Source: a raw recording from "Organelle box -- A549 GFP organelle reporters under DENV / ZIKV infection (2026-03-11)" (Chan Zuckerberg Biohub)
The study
Live A549 human lung adenocarcinoma cells, each well carrying one GFP-tagged organelle marker (six markers in all), were imaged in 3D every 6 h on a spinning-disk confocal. The four conditions were two uninfected replicate wells, dengue virus and Zika virus.

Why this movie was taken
It is one field of the dengue well C2 (9 fields with this marker), from a collection made to compare organelles across conditions; it was not chosen for what it shows. Left panel: GFP-LAMP1, a marker for lysosomes, as the archive's maximum projection, which may not span the cells' whole depth; gamma 0.7, fixed contrast, and the brightest parts can saturate. Right panel: label-free phase of the same field, one plane, reconstructed from brightfield. Scale 0.353 µm per pixel. There are four frames, at 0, 6, 12 and 18 h after the first. Virus was added a few hours before filming; the exact time and dose are not given. No channel reports which cells are infected. Cells can move, divide or detach unseen between frames. Bleaching, drift and focus are uncorrected. Fields of one well may overlap and are not independent replicates.

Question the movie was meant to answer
Do the brightness, number or arrangement of the LAMP1 signal, or the cells' shape and number, change over 18 h in the dengue well, and does this differ from uninfected and Zika wells?

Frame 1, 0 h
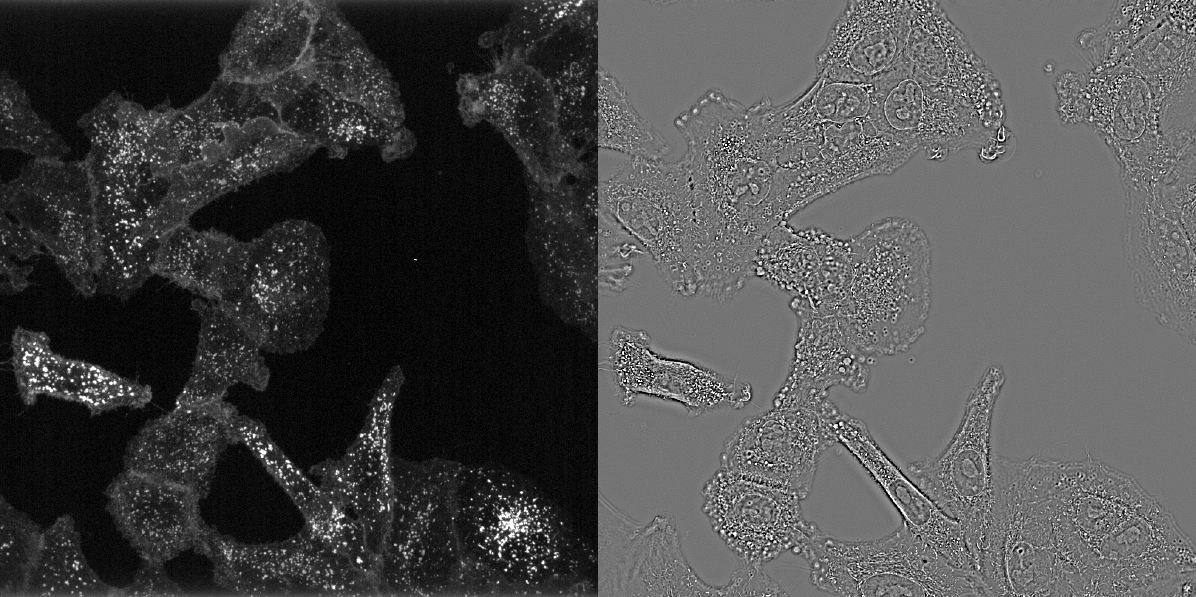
These A549 cells are epithelial-like lung cancer cells growing as islands with open gaps, and GFP-LAMP1 marks the membranes of their late endosomes and lysosomes. These acidic organelles digest endocytosed and autophagic cargo, and motors carry them along microtubules between the perinuclear region and the cell edge. In other work, dengue virus enters by endocytosis, fuses from acidified endosomes, then replicates on ER membranes and alters autophagy. The experiment asks whether that later phase changes lysosome number, brightness or placement, or the cells themselves.

A few hours after virus addition, most cells are still spread and attached, with nuclei and nucleoli clear in phase. Their lysosomes are mostly discrete puncta scattered through the cytoplasm, though one cell in the lower group gathers them in a dense cluster, probably perinuclear. Faint LAMP1 also outlines cell borders, consistent with the fraction that travels via the plasma membrane and which overexpression can enlarge. The isolated elongated cell and the narrow bridging cell hold brighter, larger-looking puncta; uneven reporter expression, or a thicker cell body stacking lysosomes in the projection, could explain this as well as stress could. Some edges carry small knobs, so minor blebbing or retraction is possible. None of these differences identifies an infected cell, so this frame is the baseline.

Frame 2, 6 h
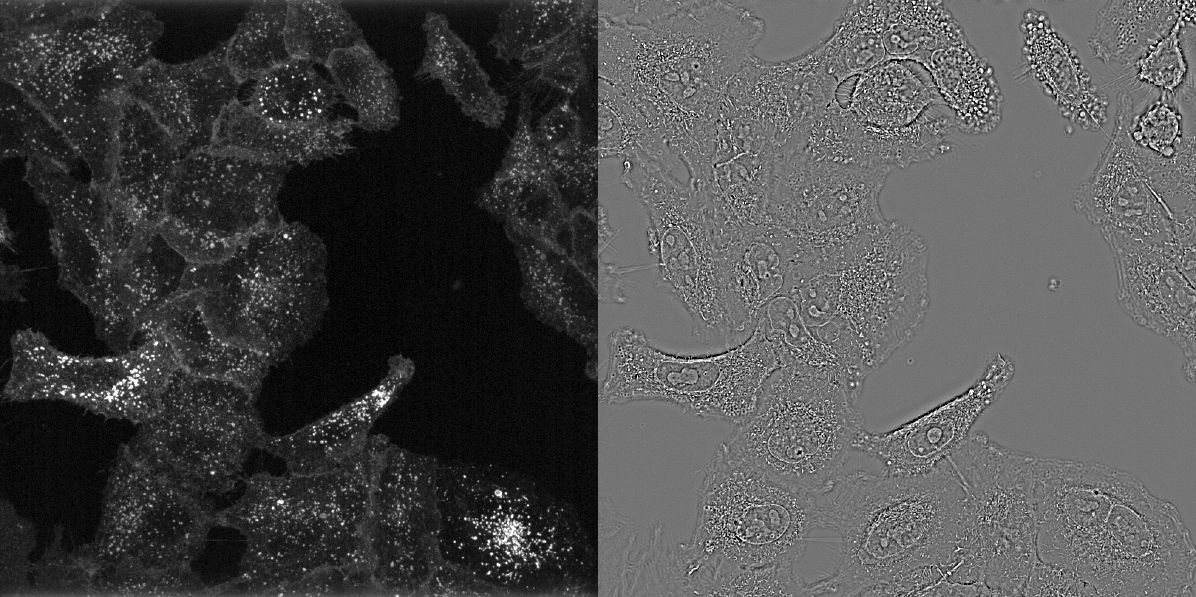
The cells are mainly spreading and migrating: they cover about 73% of the field, up from about 61%, and the upper and middle groups have joined into a more continuous sheet with LAMP1-marked membrane along new contacts, so adhesion remains good. Lysosomes keep their scattered arrangement, but bright puncta thin out from about 35 to 27 per 1000 µm² of cell while the total count per area hardly changes. Flatter cells stacking fewer lysosomes, cell exchange, bleaching or focus could contribute; uninfected and Zika fields fade over the same hours, so dengue need not be involved.

The formerly isolated bright cell, if it is the same one, has spread and reached the island yet keeps bright, large puncta, which favours high reporter expression or lysosome content over thickness alone. The lower cell's dense cluster also persists, suggesting a stable, dynein-biased arrangement rather than a new response. The broad gap-facing cell keeps its lysosomes between nucleus and free edge, as at 0 h.

In the upper group, one cell is thick and rounded, with large lysosomes around a dark centre and thin fibres at its edge, so it may be entering mitosis or retracting. Small rounded, blebbed cells near the right-hand group suggest local stress or detachment, but none of this identifies dengue infection; uninfected fields also contain blebbed, rounded cells.

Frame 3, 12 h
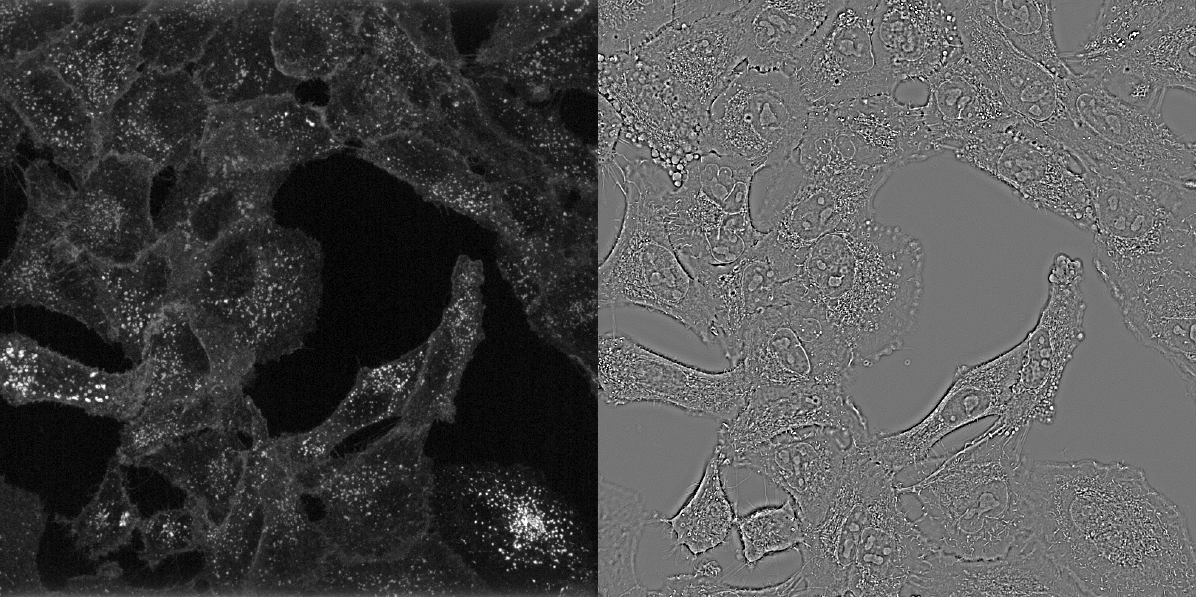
The cells are still mainly migrating and building contacts, and now cover about 81% of the field: the upper and right-hand groups meet across the top of the gap, and more nuclei crowd the upper sheet, through arrivals, division or both. From the lower group, a pair of elongated cells now reaches far into the gap where a single cell protruded at 6 h. The thick cell with large lysosomes and the blebbed cells near the right group are no longer recognisable, so they may have respread, divided or detached. Widespread cell loss is not apparent.

Most lysosomes remain separate puncta, with bright ones scarcer again, as in uninfected fields. The broad cell facing the gap still holds most of its lysosomes between nucleus and free edge, as it did at 0 and 6 h, though the group is a little looser; this looks like a kept polarity more than new outward transport. The lower cell's dense cluster persists for a third frame, with its outer edge still free and its neighbour still touching.

Two small, compact cells joined at a narrow point stand at the lower left, about where one broad, single-nucleus cell lay at 6 h; they are probably its daughters, though the division itself was not seen and retracting cells remain possible. Their lysosomes are crowded by the small cell bodies. Local gaps and beaded edges suggest uneven retraction, but no shared lysosomal response points to dengue.

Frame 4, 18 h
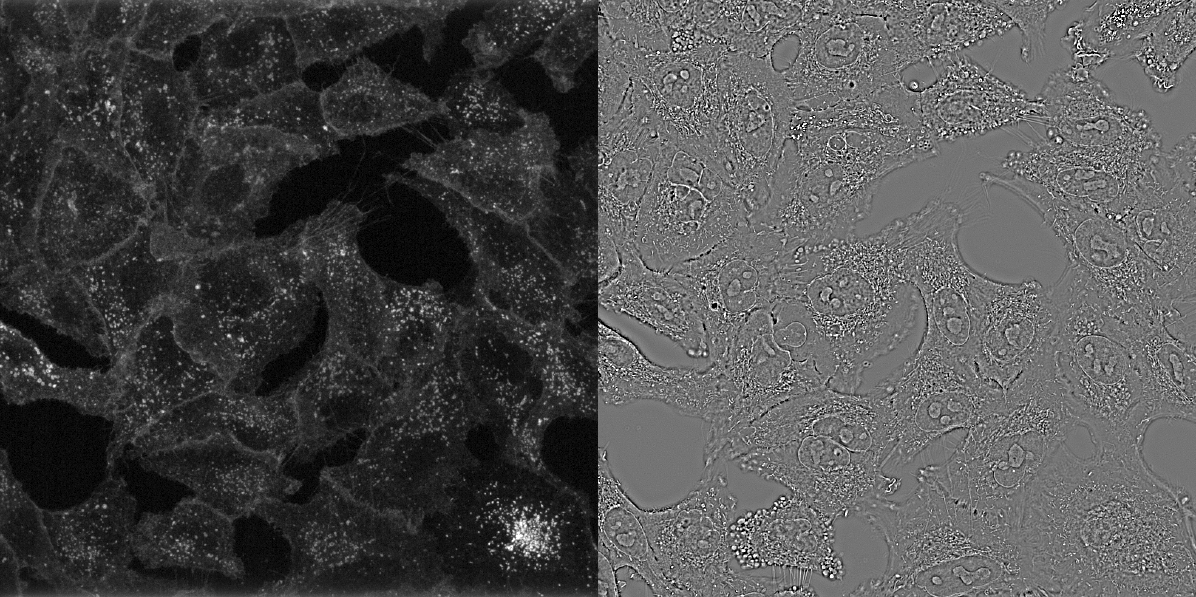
The cells have largely filled the central gap by migrating and spreading from its lower side, and now cover about 90% of the field. The protruding pair seen at 12 h is replaced by a broad bridge of flattened cells that reaches the right-hand group, leaving smaller holes. New openings at the upper right, crossed by thin probable retraction fibres, show that the contacts joined there at 12 h were partly temporary; the cells remain motile rather than settling into a sealed sheet.

Lysosomes remain mostly separate puncta and nearly as dense per cell area as at 0 h, but bright ones have dropped by about half over 18 h. Uninfected and Zika fields fade by similar amounts, so this is not a dengue effect on present evidence. As neighbours close in on the formerly gap-facing cell, its nucleus sits nearer the cell centre and its lysosomes lie around it, so its one-sided arrangement relaxes as the broad free edge is lost. Another cell bordering a hole holds its lysosomes between nucleus and free edge, perhaps reflecting microtubule polarity. The lower cell keeps its dense cluster even though neighbours now cover its formerly free edge, so the cluster probably does not depend on that edge.

Two spread cells stand where the compact pair was, so the pair has probably respread; one has a strongly blebbed margin but no obvious lysosome clustering. Local stress or incomplete spreading is possible, and no net cell loss is visible.

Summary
A549 cells adhere and migrate as a loose epithelial sheet. Their lysosomes digest endocytosed and autophagic cargo, and motors set their position along microtubules. At 0 h the cells formed islands covering about 61% of the field, with LAMP1 mostly in scattered puncta. By 6 h the upper and middle groups had joined. By 12 h the upper sheet met the right-hand group, an elongated pair reached into the gap, and two compact cells, probably daughters, stood where one had been. By 18 h flattened cells bridged the central gap and coverage was about 90%, while contacts at the upper right had reopened. Puncta grew steadily dimmer at nearly constant number per cell area. Thick or blebbed cells came and went, and their fates were not seen. One lower cell kept a dense lysosome cluster in all four frames. Arrivals, division or both raised cell coverage, so the population stayed adherent and motile.

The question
Partly. This field shows no shared lysosome clustering, dispersal or swelling, and no net cell loss. Detected puncta stay near 80 per 1000 µm² of cell, but bright ones fall by about half over 18 h (roughly 35 to 16 per 1000 µm²). Three uninfected fields lose 36–61%, a Zika field 50% and a second dengue field 51%, so the fading is not dengue-specific. Flat cells that stayed in view, such as the clustered one, also faded, so flattening is not the whole cause; bleaching, focus or culture age could be. Cell coverage rose in every field compared, and dense lysosome clusters and blebbed cells also occur without virus. A few fields cannot exclude a small difference, and infected cells are unmarked. Healthy-looking cells do not argue against infection: A549 cells that were all dengue-infected looked like mock cells at 28 h in other work (PMC3966871).

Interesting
The lower cell's cluster lies beside what look like two close nuclei at 0 and 6 h. If the cell is binucleate, paired or amplified centrosomes might gather lysosomes through dynein. Similar clusters in uninfected wells make a viral cause unnecessary. The cluster's persistence is clear; its cause is a guess. Staining centrosomes and microtubules, then inhibiting dynein, would test it.

The broad gap-facing cell held its lysosomes on the free-edge side of its nucleus at 0, 6 and 12 h, then around the nucleus at 18 h once neighbours had closed in. This suggests lysosome placement follows cell polarity, which contact can relax. In other cells Arl8 and kinesin-1 carry lysosomes outward (PMC3240744), but forcing them outward reduced protrusion in one study (PMC13703789), so their role here is open. Confidence is low to moderate, from one cell and sparse frames. Minute-scale tracking with Arl8 or kinesin-1 depletion would test it.

Strongly blebbed cells sat beside well-spread neighbours at 6 and 18 h; the one at 18 h is probably from the pair that was compact at 12 h. This could be local stress, early death, respreading after division or uneven infection. The contrast is fairly certain; the cause is not. Caspase reporters and viral-antigen staining would separate these.

